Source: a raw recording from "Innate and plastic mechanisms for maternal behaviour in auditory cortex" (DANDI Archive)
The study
Mouse pups away from the nest emit ultrasonic distress calls, and virgin females can learn to retrieve them while co-housed with a mother and litter. The authors imaged calcium in excitatory or inhibitory auditory cortex neurons of female mice during tones, pup calls and tempo-morphed calls, to ask how much call sensitivity is innate and how experience and oxytocin shape it.

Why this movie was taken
It is one of many recordings, made to compare responses across stages of co-housing. This is mouse NV21 (C57BL/6), a pup-naive virgin at baseline, before co-housing. Two-photon imaging in vivo of a calcium indicator (type not stated) in excitatory neurons; a cell brightens as calcium rises with firing. Pup calls with changed intervals between syllables were played; the session label names call 61f, listed as a prototype. Sound times are not stored. One grey panel, 3.9 frames per second, 59.14 s taken from within a longer recording (raw frames 383-616 of 1220). Three-frame running mean (0.8 s), light smoothing, fixed contrast, gamma 0.7; no correction for motion or bleaching. Scale not recorded; orientation may be rotated or mirrored. It was not chosen for its content and may be uneventful.

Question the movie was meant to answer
Do excitatory neurons of a pup-naive female change in brightness while morphed pup calls are played, and if so which cells, when and for how long?

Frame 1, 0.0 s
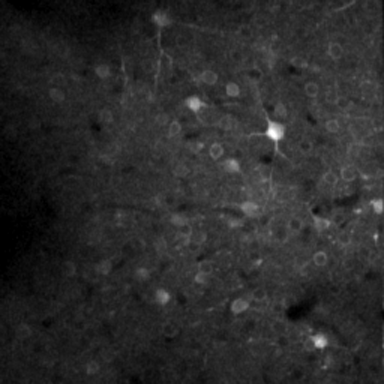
This is auditory cortex of a living, pup-naive female mouse, where excitatory neurons carry a calcium indicator. When such a neuron spikes, voltage-gated calcium channels open and its cytoplasm fills with calcium, which pumps and buffers then clear. A short burst therefore usually appears as a fast rise and a decay over about a second or more. The experiment probes whether calls with altered syllable timing already drive these cells before maternal experience, when inhibition and intrinsic tuning probably decide which neurons respond.

Many somata show as dim rings because the indicator fills the cytoplasm but is largely kept out of the nucleus, the usual look of healthy cells at low calcium. The faint haze between them is neuropil, fine dendrites and axons, crossed by dark, unlabelled blood vessels. A few cells are bright and filled, and the brightest, near the centre of the close-up, shows several dendrites. One frame cannot tell whether it is firing, expresses more indicator, or has indicator in its nucleus, as overexpressing or unhealthy cells can.

Most of the labelled population thus looks quiet, with activity probably sparse, as is typical of superficial auditory cortex. Brightness changes over time will be the real test, and without sound times even these cannot be tied to a particular call.

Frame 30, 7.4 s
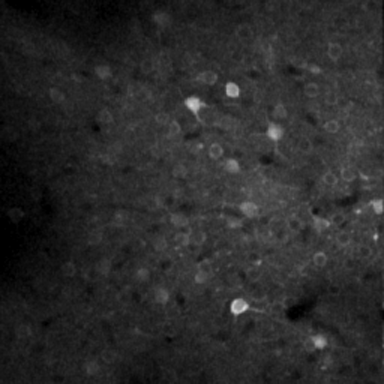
Excitatory neurons are active both in turn and, once, as a small group, against a mostly steady population. The brightest cell was evidently coming off a burst at the start: its soma and dendrites dim sharply within 1.3 s, then more slowly, as pumps and buffers presumably clear calcium. It stays filled and fairly bright afterwards, so high expression or nuclear indicator probably adds to its baseline. The dendrite-bearing cell near the top edge of the tissue fades too.

At 2.6 s a short branched process flares, probably a dendrite whose soma lies outside the focal plane. Within about a quarter of a second a nearly invisible ring-shaped cell across the tissue almost triples its calcium signal and a filled neuron near it rises slightly. All three fall again within about a second, which suggests shared input. A ring-shaped cell upslope of the large vessel also swells and fades three times, last near 6.4 s.

By 6.1 s a filled neuron brightens, followed by its rounder neighbour; both are declining at 7.4 s, the first further. A more distant ring-shaped cell, slightly raised at 3.3 s, peaks at 6.9 s with its process lit. Many other rings hold position and brightness, which argues against a focus shift. Call preferences or spontaneous firing could explain either pattern.

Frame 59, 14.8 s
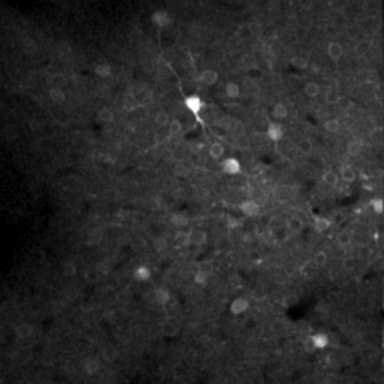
Several neurons burst close together and others follow singly, strongly enough for calcium to rise in their dendrites, probably through back-propagating spikes. A filled neuron beyond the large dark vessel climbs from about 8.7 s, and it and the cell near the top edge peak together at 9.7 s with branches lit. A small cell between the vessel and the tissue centre nearly doubles by 10.0 s and a cell at the tissue edge rises by 10.2 s, so four neurons peak within half a second. The top-edge cell's branches have mostly faded by 11.3 s while its soma keeps more than half its rise, and the vessel neuron decays over several seconds.

Another filled cell rises from 12.5 s and is already past its peak at 13.6 s. By 14.6 s the filled neuron active at 6.1 s bursts again, more strongly, with branches visible far from its soma, and a nearby cell peaks just after it.

The round neighbour that rose with it at 6.1 s only decays this time, so their pairing is not fixed. The distant ring-shaped cell dims from a bright rim to an even fill, perhaps because nuclear calcium clears more slowly. Repeat firing fits recurring calls or spontaneous bursting; most other rings stay quiet.

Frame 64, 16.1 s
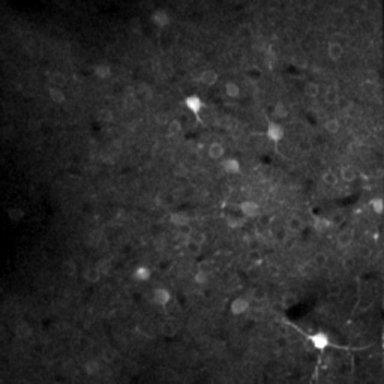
Activity passes from one excitatory neuron to others while most of the population stays quiet. The filled neuron beyond the large vessel, which peaked at 9.7 s, fires again: its calcium climbs from 15.4 s and levels off by 16.1 s, with dendrites lit on several sides. A thin branch farther off brightens in step, so it probably belongs to this cell. The climb takes about three-quarters of a second, no longer than the running mean itself, so its slope cannot show whether the neuron fired a tight burst or a longer spike train.

The neuron bursting at 14.8 s has stopped or slowed. Its distant dendrites are nearly dark by 15.6 s while its soma stays bright, as expected if thin processes, with more membrane per volume, clear calcium faster. The round cell beside it fades too. Meanwhile another filled neuron nearby brightens slightly, its short processes lit, and a cell across the tissue rises modestly by 16.1 s.

These opposite changes argue against a focus shift, but cannot show whether calls drove them.

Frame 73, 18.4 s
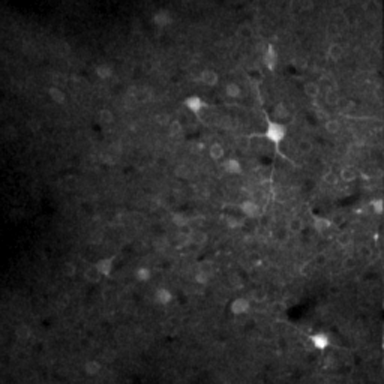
A small group of excitatory neurons fires together, then a single neuron bursts. Near 16.6 s the ring-shaped cell across the tissue triples its calcium signal, its filled neighbour more than doubles, and the short branched process flares: the same three structures that rose together at 2.6 s. A spindle-shaped cell joins them, lighting at both poles, probably where dendrites leave the soma, and peaks near 16.9 s. The return of the same set makes shared input more likely than coincidence. The process is largely gone by 17.4 s and the somata decay.

The filled cell near the middle of the close-up, dimming or steady until 17.9 s, then brightens abruptly by 18.4 s along dendrites extending in several directions. Calcium rising together in soma and branches fits spikes back-propagating through voltage-gated channels. Its rise is about as fast as that of the neuron beyond the large vessel, both limited by the running mean.

That neuron has probably stopped or slowed its firing. Its dendrites fade sharply by 17.4 s while its soma stays bright, repeating the faster clearance in thin processes. A distant cell with short processes rises from 17.9 s. Most rings remain quiet, and call-driven and spontaneous activity are indistinguishable.

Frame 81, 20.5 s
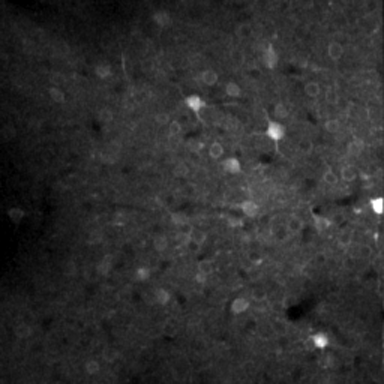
The central neuron's burst ends and another excitatory neuron takes over. Its soma and dendrites are brightest near 18.7 s, then its calcium falls from the outside in: the fine distal branches fade by 19.7 s, while the proximal stumps and soma remain lit at 20.5 s. This again fits slower clearance in thicker compartments, with little sign of renewed firing.

A neuron cut by the edge of the imaged tissue, moderately bright until 19.7 s, jumps by 20.2 s and stays very bright, probably from a tight burst. By 20.5 s a thin isolated process lights on the opposite side of the tissue, probably a dendrite of an out-of-plane cell, and a dim cell appears in the far dark margin. The distant cell that rose from 17.9 s has faded.

A few rings sharpen together, so a slight focus shift may contribute to the weaker changes, though not plausibly to the edge cell's surge. Whether a call triggered it remains unknown.

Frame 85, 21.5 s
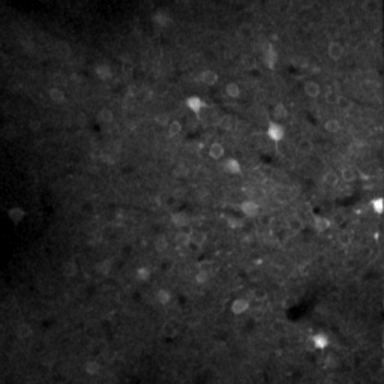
The neurons that fired recently are now recovering, while two weaker calcium rises come and go. The edge cell's calcium stays high until about 21.2 s and begins to fall by 21.5 s, when its soma shows shading again instead of a uniform glare. A plateau of about a second probably reflects several spikes plus slow indicator unbinding, though the running mean and the display's upper limit stretch it.

The dim cell in the dark margin keeps brightening to 21.0 s and is already fading by 21.5 s. That rise and decay fit a burst in a weakly visible neuron better than a lasting focus change. A filled cell downslope of the two upslope neurons rises by about a third near 20.7 s and has mostly recovered by 21.5 s.

The thin isolated process fades by 21.2 s and is lost by 21.5 s, while the two filled upslope neurons keep bright somata as their fine dendrites dim. This again fits faster clearance in thin branches. Several rings and the haze between them dim together by about a tenth, which could be falling neuropil activity or a small focus shift.

Most rings stay quiet, with no strong response shared by most somata.

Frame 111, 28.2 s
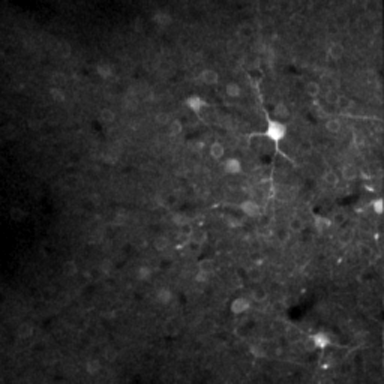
One excitatory neuron dominates a quiet spell, then several structures light up close together. The edge cell's first burst decays until about 23.8 s, then its calcium climbs again from 24.3 s to a second peak near 25.3 s and decays once more. Its neighbours hold their places and no other strong soma burst accompanies it, so it is probably firing on its own drive, and its dimming at 23.8 and 28.2 s is recovery between bursts.

The right-hand, central neuron of the two filled upslope cells loses calcium slowly until about 27.6 s. By 28.2 s its soma is intensely bright and its dendrites are lit well beyond the proximal stumps, so it probably fired a tight burst whose spikes back-propagated.

By then the neuron beyond the large vessel also shows long dendrites as its soma begins to brighten, and thin processes light elsewhere, probably from out-of-plane cells. This could reflect shared input, perhaps from a call, or a brain-state change. The tissue starts to shift slightly by 28.2 s, which may expose some processes but does not explain the somatic rises.

A long process flares at 23.8 s and is gone by 24.8 s, consistent with a brief dendritic or axonal transient.

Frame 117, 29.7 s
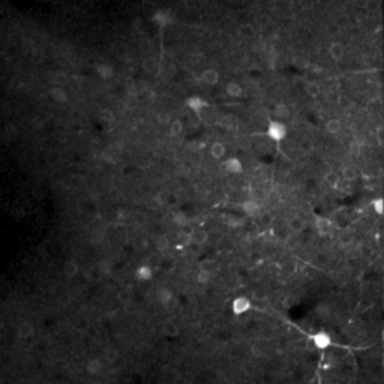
Several excitatory neurons now fire within about a second of each other, mostly different cells from the group that rose near 16.6 s. The neuron beyond the large vessel climbs to an intense, sustained soma signal by 28.7 s, so its long dendrites at 28.2 s were probably the onset of a burst rather than a focus effect.

A ring-shaped neuron on the vessel's other side, the one active near 7 s, brightens from 28.4 s and peaks around 28.9 s. Its bright rim around a dimmer nucleus fits cytoplasmic calcium entry. The process lit between these two neurons may be overlapping dendrites and does not show a synapse. A distant filled cell and the top-edge neuron, with its long dendrite, also brighten by 28.9 s, and the filled cell downslope of the upslope neurons rises by about a third.

Meanwhile, the upslope neuron's fine dendrites fade before its soma, as in earlier recoveries. Shared input, call-driven or spontaneous, is plausible, but most rings stay quiet. Scattered thin processes appearing together at 29.7 s may partly reflect the small tissue shift under way.

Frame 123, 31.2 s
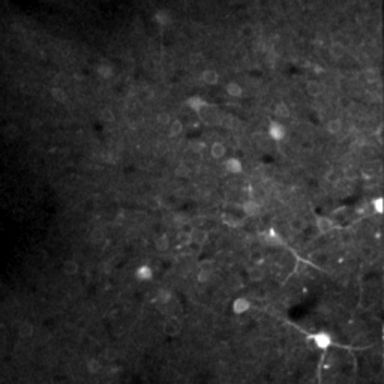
The edge cell bursts again and an excitatory neuron lying mostly outside the focal plane probably becomes active as several neurons from the recent cluster recover. The edge cell, which had decayed since its burst near 25 s, climbs from 29.4 s to a new peak by 30.2 s and stays very bright, its dendrite clearer by 31.0 s. The out-of-plane neuron's branched dendrite, barely visible at 29.7 s, lights along its length by 30.2 s and stays lit to 31.2 s, joining a hazy wedge that may be the edge of its soma. More than a second of signal suggests repeated spikes, although the tissue shifts most at this time, so focus may contribute to the scattered processes.

The filled cell downslope of the upslope neurons also peaks near 30.2 s, about 40 percent above its level half a second earlier. The ring-shaped neuron's bright rim becomes an even, dimmer fill by 30.5 s, again consistent with slower nuclear clearance. The nearby half of the process linking it to the neuron beyond the vessel fades too, while the far half stays lit with that still-intense neuron, supporting overlapping dendrites of two cells.

The upslope and top-edge neurons lose their dendritic signal, and a distant filled cell brightens again by 31.2 s. No call-locked response is evident.

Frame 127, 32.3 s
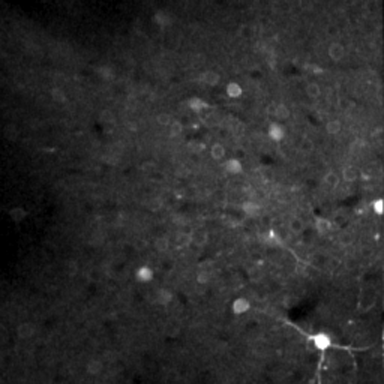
Calcium is falling in two recently active dendritic trees while one neuron stays loaded and another starts to fire. The edge cell's long dendrite fades first, nearly lost by 31.7 s, although its soma remains intensely bright. The branched dendrite of the mostly out-of-plane neuron holds until 31.5 s, then dims, its side branch ahead of the main shaft, which is faint by 32.3 s. This order fits faster clearance in thin processes.

Focus probably contributes, however: several rings and a thin process on the vessel-rich side sharpen while rings and small bright spots elsewhere fade, suggesting a slight shift or tilt of the tissue.

The neuron beyond the large vessel keeps its soma and proximal dendrites bright, more than three seconds after its burst, which suggests continued spiking as well as slow decay. A round upslope cell brightens with a crisp rim and nearly doubles by 32.3 s. Quiet rings vary by only about a tenth, so focus alone does not explain this calcium rise. No shared, call-like response is evident.

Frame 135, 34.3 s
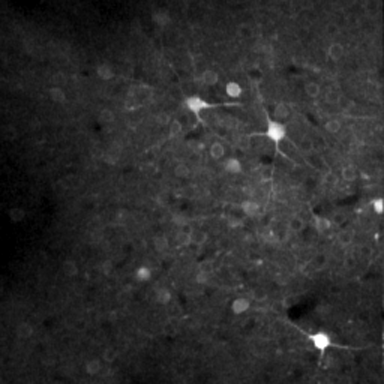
Two filled upslope excitatory neurons begin bursting almost together, the closest pairing so far of these two cells. Both somata are steady or dimming slightly until 33.5 s. By 34.1 s both have brightened along their proximal dendrites, and by 34.3 s calcium is high in both trees, with fine branches lit well beyond the somata, as expected from back-propagating spikes. Neighbouring rings keep their sharpness, so focus cannot explain this. Thin processes also brighten around and beyond them, probably their own distal branches plus some from other active cells. Shared input, from a call or spontaneous network activity, is plausible, though the running mean blurs exact synchrony and most rings stay quiet.

The round upslope cell continues its rise to a peak near 33.3 s, its bright rim strongest around 33.0 s before giving way to an even fill, as expected for calcium entering the cytoplasm first. The out-of-plane neuron's dendrite is lost by 33.3 s. Beyond the large vessel, the neuron's dendrites dim by more than a third while its soma stays bright, suggesting that its firing is slowing.

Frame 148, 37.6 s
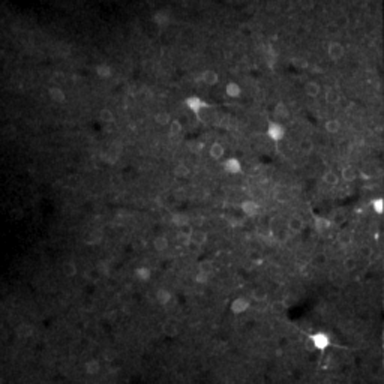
The paired burst ends and firing passes to single excitatory neurons, including one downslope of the pair. The left-hand cell's soma and dendritic tree peak at 34.8 s, while its partner peaks at 34.6 s, so their bursts overlapped closely. The round upslope cell, which had begun to decay, peaks again at 34.8 s with them, which supports local shared input. Most fine branches of the pair fade by 35.3 s. The proximal stumps and somata are still lit at 37.6 s, again consistent with faster clearance in thin processes. Thin outlying processes around the left cell brighten and vanish with it, supporting the idea that many are its own distal dendrites.

The downslope neuron, steady through 35.8 s, brightens by 36.6 s and peaks near 37.1 s with a thin process lit, then starts to fall. The edge cell bursts again over the same period, climbing from about 35.5 s to a peak near 36.7 s. Their delay of about two seconds argues against one brief trigger for them and the pair.

Beyond the large vessel, the neuron's dendrites brighten again near 34.8 and 36.1 s, so its firing resumed, then dim by 37.6 s. Most rings stay quiet.

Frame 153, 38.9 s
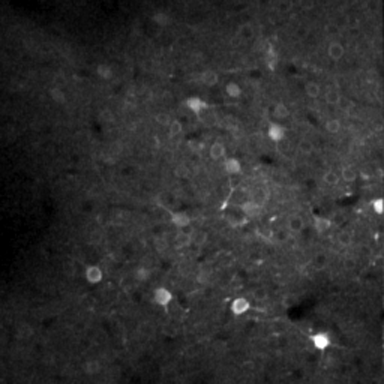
Several excitatory neurons are recruited within about half a second, and the core of the cluster is a group seen before. The ring-shaped neuron beside the large vessel leads: its even fill becomes a bright rim by 38.4 s, which fits fresh cytoplasmic calcium outpacing entry into the nucleus, and a nearby process lights as well. By 38.9 s a nearly invisible ring-shaped cell across the tissue has become a bright ring, the filled neuron between it and the leader brightens with its short process lit, and a branched process lights from its thick end. These last three also rose together at 2.6 and 16.6 s. A spindle-shaped cell near the tissue centre and its dendrite brighten over the same frames.

The branched process ends near a filled soma that is dimming, so it probably belongs to an out-of-plane cell.

A third co-activation of the same set makes shared input likely, whether from a call or from spontaneous network activity, and the vessel-side ring, which did not join clearly before, suggests that membership varies. The surrounding neuropil also brightens by about a tenth, which could reflect input to many fine processes or a little focus shift. The upslope pair keeps decaying, and many rings stay quiet.

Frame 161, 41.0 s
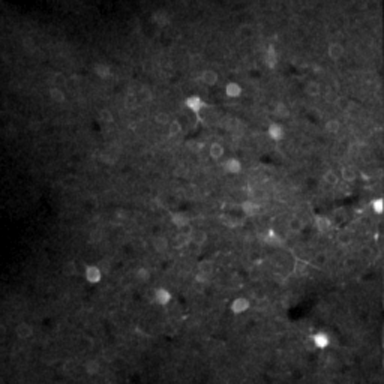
The cluster of bursts winds down and a different dendritic tree becomes active. The ring-shaped neuron beside the large vessel loses its process by 39.7 s, and its bright rim turns into a dimmer, even fill by about 40.2 s. This repeats its earlier recoveries and fits cytoplasmic calcium falling while nuclear calcium lags. The filled neuron next to it peaks around 39.4 s, then decays, while the newly lit ring beyond fades more slowly. The branched process loses its thin branches by 39.7 s and its thick end about a second later.

By 40.7 s a forked dendrite and a hazy wedge with a bright spot appear, absent at 40.2 s. This is probably the mostly out-of-plane neuron active near 30 s, now firing again. Upslope, the round cell rises by nearly half to a peak near 40.7 s, and the left-hand filled neuron brightens modestly. The edge cell also reaches another peak near 40.4 s. The tissue holds its position over these frames, so focus is an unlikely cause of rises this size, though it may affect the faintest dendrites. No broad response of most somata follows.

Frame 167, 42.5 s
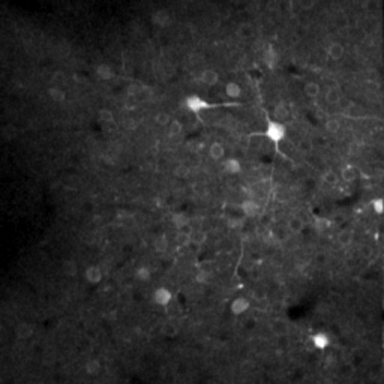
The two filled upslope neurons burst close together again, the pair that overlapped near 34 s. The right-hand cell leads: it is steady through 41.5 s, begins to light its dendrites by 41.7 s, and by 42.5 s has an intense soma and branches extending in several directions, as expected from back-propagating spikes. Its partner follows by 42.0 to 42.2 s, mainly along one thick dendrite, while its lower branch stays dim. A second pairing hints at shared input, but each cell has also burst without the other, the right-hand one near 18.4 and 28.2 s and the left-hand one near 6.1 and 14.6 s, so the coupling is loose. The running mean blurs the lag.

A thin process in line with the leader's descending dendrite lights by 42.2 s. It stayed dark during the leader's bursts near 18.4, 28.2 and 34.3 s, so it is more likely a neurite of another cell than a continuation. The out-of-plane neuron's forked dendrite fades by 41.5 s, so its activity was brief, and the ring-shaped cell across the tissue dims as its calcium clears. Some rings sharpen, so a small focus shift may contribute to the weakest changes but not to the paired burst.

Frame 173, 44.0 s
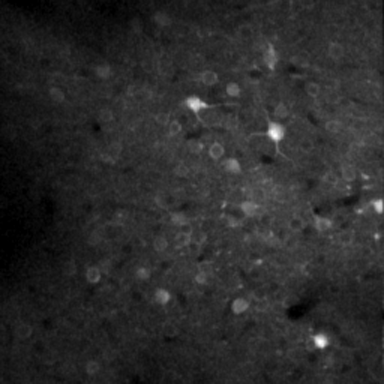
The paired burst ends, and both upslope neurons clear calcium from their fine branches first. In the right-hand cell, the ascending dendrite and the long descending process are still visible at 42.8 s, weaken by 43.0 s and are largely lost by 43.5 s, while the soma and proximal stumps stay lit at 44.0 s. The separate thin process farther along the descending line, with the bright spot at its end, fades over the same frames, but similar timing alone does not make it part of that dendrite. The partner's thick dendrite holds longer and thins mainly after 43.3 s, consistent with its slightly later onset and slower clearance in a larger compartment.

Two filled neurons across the tissue rise by about a third to a half and peak at 42.8 s, just after the pair, so any shared input may have reached them weakly too.

A spindle-shaped cell farther upslope brightens modestly from 43.8 s, with a bright spot at its lower pole, perhaps weak firing. Several rings nearby soften, however, so a small focus shift could contribute to this and to the loss of the finest branches.

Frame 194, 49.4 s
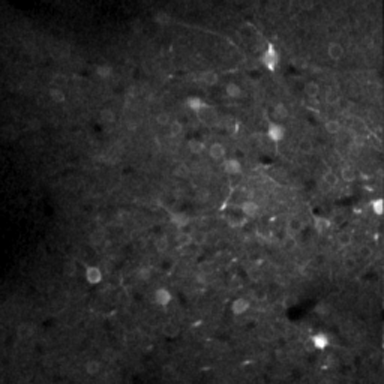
A single-cell burst gives way to a quiet spell of a few seconds, then the recurring group of excitatory neurons fires again. The neuron beyond the large vessel fires first: by 45.1 s calcium fills dendrites on several sides, fading through 46.6 s while its soma stays bright. The upslope pair meanwhile continues to decay without a new burst.

By 49.4 s, after little sign at 48.6 s, the spindle-shaped upslope cell is intensely bright at both poles, with a long dendrite lit. Its dimming from 45.8 to 48.6 s shows that the modest brightening at 44.0 s did not lead straight into this burst. With it, the ring-shaped cell across the tissue gains a bright rim and process, its filled neighbour rises, and the branched process lights: the same set as at 16.6 and 38.9 s. The edge cell starts another burst from about 49.2 s, and many thin processes light throughout the tissue, probably including branches of out-of-plane cells.

A fourth return of much the same group, first seen at 2.6 s, argues for shared input, from a call or a brain-state change, rather than chance overlap. Some rings and the left-hand upslope cell soften, so focus may expose some processes, but it does not explain these surges. Most somata stay quiet.

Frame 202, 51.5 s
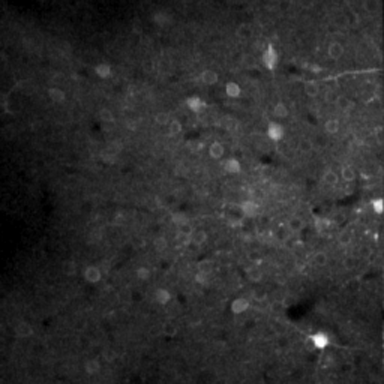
The broad recruitment breaks up into staggered recoveries and a few new onsets. The spindle-shaped cell's long dendrite and the central branched dendrite are largely lost by 50.2 s, while the spindle soma dims more slowly, again fitting faster clearance in thin processes. The ring-shaped cell across the tissue stays bright through 50.7 s, then falls to a dim ring by 51.2 s, so its calcium outlasts most of the fine-process signal. A distant upslope cell rises from 50.2 s, peaks near 50.7 s and fades.

By 51.2 s a long dendrite, absent at 50.7 s, lights beyond the spindle cell and strengthens by 51.5 s; its soma is probably out of plane. The round upslope cell brightens with it, and the neuron beyond the large vessel shows dendrites on several sides by 51.5 s, probably a new burst. Shared input is possible, but several rings sharpen too, so focus may contribute to the dendrites' appearance. Most somata remain quiet.

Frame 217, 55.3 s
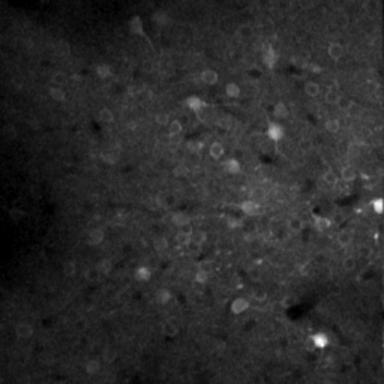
Excitatory neurons fire mostly in sequence, with a small cluster near 54 s. The long dendrite beyond the spindle-shaped cell fades by 52.2 s and is nearly lost by 52.7 s, while the round upslope cell dims. The right-hand upslope neuron brightens modestly, its proximal dendrites lit by 52.7 s, peaks at 53.0 s and recovers within about half a second, probably after a few spikes.

A neuron beside the top-edge cell, nearly invisible until now, emerges at 53.3 s and peaks near 54.0 s with a dendrite lit, then fades. Its soma and dendrite lie apart from those of the top-edge neuron that burst near 10 and 29 s, which stays dim. The edge cell bursts again at almost the same time, peaking near 54.3 s. The thin process ending in a bright spot flares at 54.0 s and is mostly gone by 54.8 s. It lit near 42.5 s with the right-hand upslope neuron, but this time that neuron is not bursting, so it probably belongs to another cell.

A filled cell farther from the large vessel rises weakly through 55.3 s. The left-hand upslope neuron's soma and dendrites show no clear calcium rise, so the modest event in its partner did not recruit it.

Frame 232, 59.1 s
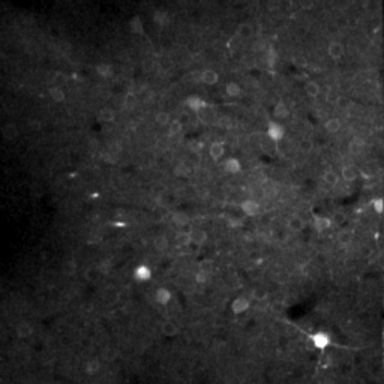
Three excitatory neurons burst within a short window, another cluster of onsets. The neuron beyond the large vessel and two neighbouring filled cells farther from it are dimming or steady until 56.6 s. By 57.3 s all three are bright, and the vessel neuron's dendrites are lit. Their courses then diverge: the rounder neighbour peaks near 57.3 s and decays, the other climbs until 57.9 s and stays high, and the vessel neuron keeps its dendrites lit to 59.1 s, probably by continued spiking. Shared input could start these bursts while each cell's own drive sets their duration.

A long process between the round cell and the vessel neuron fades by 58.4 s; its owner is uncertain. A margin process also flares and fades. Three fixed spots there, faint at first, intensify by 59.1 s, probably neurites of out-of-plane cells crossing the focal plane. Most rings stay quiet. Firing thus remains sparse to the end, and no change can be assigned to a call.

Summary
Excitatory neurons in this auditory cortex fire sparsely, partly in loose turns and partly in small groups that recur. Spiking lets calcium into the soma and, probably through back-propagating spikes, into the dendrites. Fine branches then clear within about a second, while somata take one to several seconds. One set, a ring-shaped cell across the tissue, its filled neighbour and a short branched process, rises together at 2.6, 16.6, about 39 and 49.7 s, and the spindle-shaped upslope cell joins strongly at 16.9 and 49.7 s. Other clusters form near 9.7-10.2, 28-29, 54 and 57.3 s, with different members. The neuron beyond the large vessel bursts repeatedly (9.7, 16.4, from 28.2, 45 and 57.3 s), and its dendrites stay lit from 28.2 to about 37 s, probably by continued spiking. The edge cell bursts often from 20 s on (near 20.5, 25.3, 30.2, 36.7, 40.4, 50.2 and 54.3 s). Two upslope neurons burst almost together near 34 and 42 s. Most ring-shaped somata stay dim, although the neuropil brightens by 5-10 percent every several seconds. A slight tissue shift, largest near 28-32 s, may expose some faint processes, but does not explain the strong bursts.

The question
Partly. Individual excitatory neurons clearly change brightness during the recording: the right-hand, central upslope neuron (18.4, 28.2, 34.3, 42.5 s), its left-hand partner (6.1, 14.6, 34.3, 42.2 s), the neuron beyond the large vessel, the edge cell, the ring-shaped neuron beside the vessel (6.9, 28.9, 38.9 s) and the recurring group. Dendritic signals usually last about one to two seconds; somatic signals fall by half in about 0.5 to 3 s, except during repeated firing. Whether calls caused any of this cannot be answered, because sound times are missing. The recurring group is the best candidate for a shared response, but its intervals (about 14, 23 and 10 s) are irregular, and cortical ensembles are found in both spontaneous and sensory-evoked activity (visual cortex, PMC8376248). Call-driven, spontaneous and state-related firing remain possible. The running mean also blurs onsets.

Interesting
1. The ring-shaped cell across the tissue, its filled neighbour and the branched process rise together four times, and their traces correlate far beyond time-shifted controls. The same three structures also rise together in another recording of the same mouse at baseline (near 1 s). They may share input or be one ensemble. Confidence is fairly high for the co-activity, low for its cause; test by aligning the full recordings to sound times and to running or arousal. The upslope pair is looser: it bursts together twice but each cell also bursts alone.

2. The ring-shaped neuron beside the vessel repeatedly changes from an even fill at rest to a bright rim during a burst, then back within about 1.5 s (6.9, 28.9, 38.9 s). In the first two bursts its centre peaks about a quarter of a second after its rim. Nuclear calcium may lag cytoplasmic calcium, which could matter for activity-dependent transcription. Confidence is moderate, because focus and overlying cytoplasm also affect contrast; test with separate nuclear and cytoplasmic indicators and faster volumetric imaging.

3. Filled, high-baseline neurons give the brightest bursts, but the largest proportional rises come from dimmer cells: nearly ninefold in the ring across the tissue, against two- to threefold in the bright upslope and vessel neurons. The brightest cells approach the display limit, so their changes are compressed, and indicator load may also alter calcium handling. I am fairly sure of the pattern, unsure of its cause; test with unclipped data, a static co-label for expression and targeted electrical recordings.

